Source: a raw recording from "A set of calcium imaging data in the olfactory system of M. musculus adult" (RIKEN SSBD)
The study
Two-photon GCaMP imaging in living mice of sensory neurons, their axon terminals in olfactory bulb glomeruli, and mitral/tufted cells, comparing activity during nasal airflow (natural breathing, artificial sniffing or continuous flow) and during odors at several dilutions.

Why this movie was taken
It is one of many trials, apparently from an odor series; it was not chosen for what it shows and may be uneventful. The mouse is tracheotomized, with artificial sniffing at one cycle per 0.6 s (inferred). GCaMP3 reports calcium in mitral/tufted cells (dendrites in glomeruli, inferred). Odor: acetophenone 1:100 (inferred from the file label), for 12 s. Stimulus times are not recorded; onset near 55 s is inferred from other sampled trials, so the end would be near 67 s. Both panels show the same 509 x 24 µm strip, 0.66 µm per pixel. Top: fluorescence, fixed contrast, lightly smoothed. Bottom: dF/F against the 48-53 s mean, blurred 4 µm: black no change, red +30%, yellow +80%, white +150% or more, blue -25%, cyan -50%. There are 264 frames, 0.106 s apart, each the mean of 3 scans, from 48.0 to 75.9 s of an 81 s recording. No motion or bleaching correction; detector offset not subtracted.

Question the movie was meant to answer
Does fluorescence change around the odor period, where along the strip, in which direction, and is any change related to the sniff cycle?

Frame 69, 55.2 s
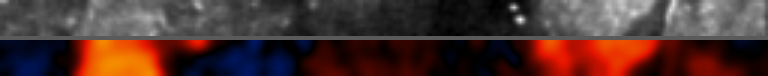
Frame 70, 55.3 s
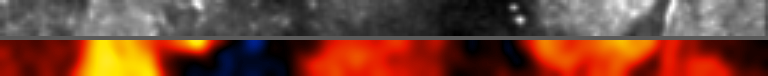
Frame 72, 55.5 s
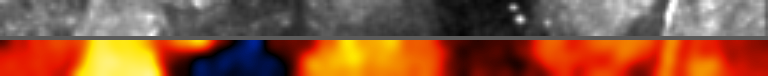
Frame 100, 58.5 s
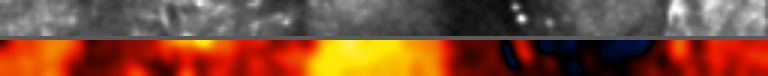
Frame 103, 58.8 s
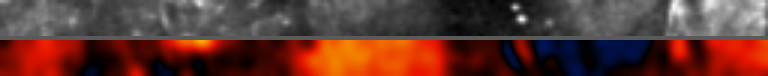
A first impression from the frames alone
A neighbor is held below baseline and misses its airflow pulse at odor onset, then is recruited over several sniffs. Seen: while the domains on both sides rise steeply, this neuropil sits 5-12% below baseline and its due airflow pulse is almost absent at 55.5 s. Its later sniff peaks climb through roughly 0, 5, 10, 18 and 27% to 40-45%, as the first responder falls. A missing pulse is better evidence of active suppression than a low mean. Inference: lateral inhibition followed by release. Against simple release: recovery begins while the first responder is near its peak, and it does not keep growing as that glomerulus sinks further. Slow odor access to less sensitive neurons, or odor blocking their airflow response before exciting them, also fits.

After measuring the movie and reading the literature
Odor skips one sniff, then recruits a patch
In 4 of 4 repeats of the same odor trial in one field, one patch of the mouse olfactory bulb nearly loses its usual response to the first sniff of odor while the patches around it light up, then builds its own response over the next few seconds; why is not known.

First, what could not be tested: no blank, other dilution, sensory-terminal movie, flow trace or manipulation is available. The cause is open, and everything below concerns one patch in one field.

Before odor, this patch of mitral/tufted neuropil pulses with every measured artificial sniff, by about 10-13% on average. At odor onset its neighbours brighten steeply and its own pulse nearly vanishes in 4 of 4 trials: 1.8, -0.1, 2.0 and 2.9%. None of 44 baseline pulses is below 6.3%. The pulse is not just shifted in phase, and the gray panel and other ROIs agree; the effect is weakest in trial 14 (z -2.1). Pulses return on sniff 2, at 11-20%. Sniff peaks then climb in the main movie through about -2, 3, 8, 17 and 27% to 45%. The reader's description is right.

Several measurements narrow it. The 'hold below baseline' is mostly the lost pulse, because the reference includes pulses: the dip passes the deepest baseline frame by 1-3% in three trials and not in the fourth. The mean stays low through sniff 3 in only two trials. Weak pulses also follow the odor: 3 of 44 are at 3% or less. The patch's edge is uncertain too, since the early-responding strip beside it shares its baseline fluctuations (partial r 0.85-0.93).

Release from inhibition by the first responder predicts that recovery tracks that glomerulus's decline. Within trials they mirror each other (r -0.93 to -0.97), which any rise beside a fall would do. Between trials they do not match (rank correlation 0.0), but four trials cannot exclude a link. The smoothed mean crosses zero with the first responder at 85-89% of peak in two trials and 54-61% in the other two. Simple release is disfavoured, not refuted; fast inhibition on the first sniff alone remains open.

Published work supplies both halves. Sensitive glomeruli adapt to strong odor while weakly responsive ones receive slowly increasing glutamate signals, and suppressed output nearly always came with reduced glutamate (PMC8059884). A preprint reports early glomeruli suppressing the output of later ones (PMC12236928). What remains new is the near-loss of the first odor sniff's airflow pulse, in one patch.

I favour first-sniff loss of drive or fast inhibition, followed by growing sensory input (about 60%, inferred). A flow dip at valve opening is about 10%. Scan averaging preserved all 44 baseline pulses, and shift at onset is at most 0.3 µm, so an artefact of processing is unlikely. The probable source, Iwata and colleagues 2017, could not be read. Imaging sensory terminals here at odor onset would decide whether the input itself is lost.

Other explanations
Probabilities are judgments and, with the 60% above, sum to about 100.

1. Lateral inhibition from the first responder, released as it falls, as the whole story (15%).
For: the first responder rises one to two frames before the others; within each of 4 trials the slow means anticorrelate at r -0.93 to -0.97.
Against: any rise beside any fall gives that. Across trials 11, 12, 13, 14 its half-decay is 1.59, 1.70, 2.01, 2.01 s and the neighbour's half-rise 2.44, 3.60, 2.97, 2.76 s. Spearman for decay area against recovery is 0.0 with n=4, too few to exclude a link. In 2 of 4 trials (11, 14) the smoothed mean crosses zero while the first responder is at 85-89% of peak; in the other two it is at 54-61%, which is more favourable to release. The sustained 'dim' glomerulus could also inhibit; not testable.

2. Reduced or mistimed airflow at valve opening (10%).
For: it would remove an airflow pulse; no flow trace exists.
Against: neighbours have strong odor pulses on that sniff, and later pulses keep their spacing. This does not exclude a flow dip.

3. Slow odor access to less sensitive neurons alone (10%). It explains the late rise but not the lost pulse.

4. Measurement artefact (under 5%). Shift at onset is at most 0.3 µm, with later drift up to 1.2 µm; no duplicated frames; gray panel agrees.

Within the 60% best reading: receptor-level suppression or reduced presynaptic drive has published support, since suppressive M/T calcium nearly always came with reduced glutamate. Fast inhibition also does. Neither was measured here.

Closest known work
Nearest opened: PMC8059884 (passages). Same: facilitating, adapting, suppressive and biphasic signals over inhalations; at high concentration the sensitive glomerulus adapts while weakly responsive ones show slowly increasing signals; suppressive M/T calcium nearly always came with lower glutamate. Differs: glutamate and jRGECO1a imaging; the passages read do not describe loss of the airflow pulse on the first odor sniff. That detail, in one patch, is all that is left as new.

PMC12236928 (opened, passages). Same: M/T cells of later-activated glomeruli are suppressed by earlier-activated ones. Differs: within-sniff suppression lasting more than 180 ms; no build-up over sniffs in the passages read.

PMC8578712 (opened, passages). Same: M/T suppression persists under GABA-B block and is eliminated by APV+NBQX; that block reduces adaptation or enhances facilitation of glutamate signals. Differs: no airflow-pulse test in the passages read.

PMC7378796 (opened, passages): sniff-locking of sensory and output neurons; cites Iwata 2017.

PMC3610170 (opened, passages): respiration-linked modulation; no match in what was returned.

PMC11908152, PMC6367436 (not opened; abstracts): interglomerular normalization model; sparse lateral inhibition.

PMC3761593 (not available).

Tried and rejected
A first peak finder skipped odor sniff 1, so the missing pulse appeared as the last 'baseline' value; redone with pulse times predicted from the baseline phase. Gray-panel dF/F is overstated by the display offset, so it was used only as a check. The edge strip as delayed signal plus bleed from the first responder: R2 0.81-0.88 with sniff-1 residuals up to 9%, so incomplete; bleed is not excluded. The left domain in trial 11 falls partly off the aligned field and its first trace was invalid; a narrower ROI was then used. Trial-by-trial matching of recovery to first-responder decay showed no relation (n=4). Phase shift, ROI choice and colour inversion were tested and do not explain the missing pulse.

Projection, averaging, excerpting: each frame averages 3 scans, so a sniff has about 5.7 samples, and the ROI is a spatial mean. The same processing preserves all 44 baseline pulses at 6.3% or more, so it is unlikely to have removed this one in 4 of 4 trials. The dF/F reference includes airflow pulses, which does exaggerate the apparent dip. The excerpt ends at 75.9 s of 81 s and does not affect onset.

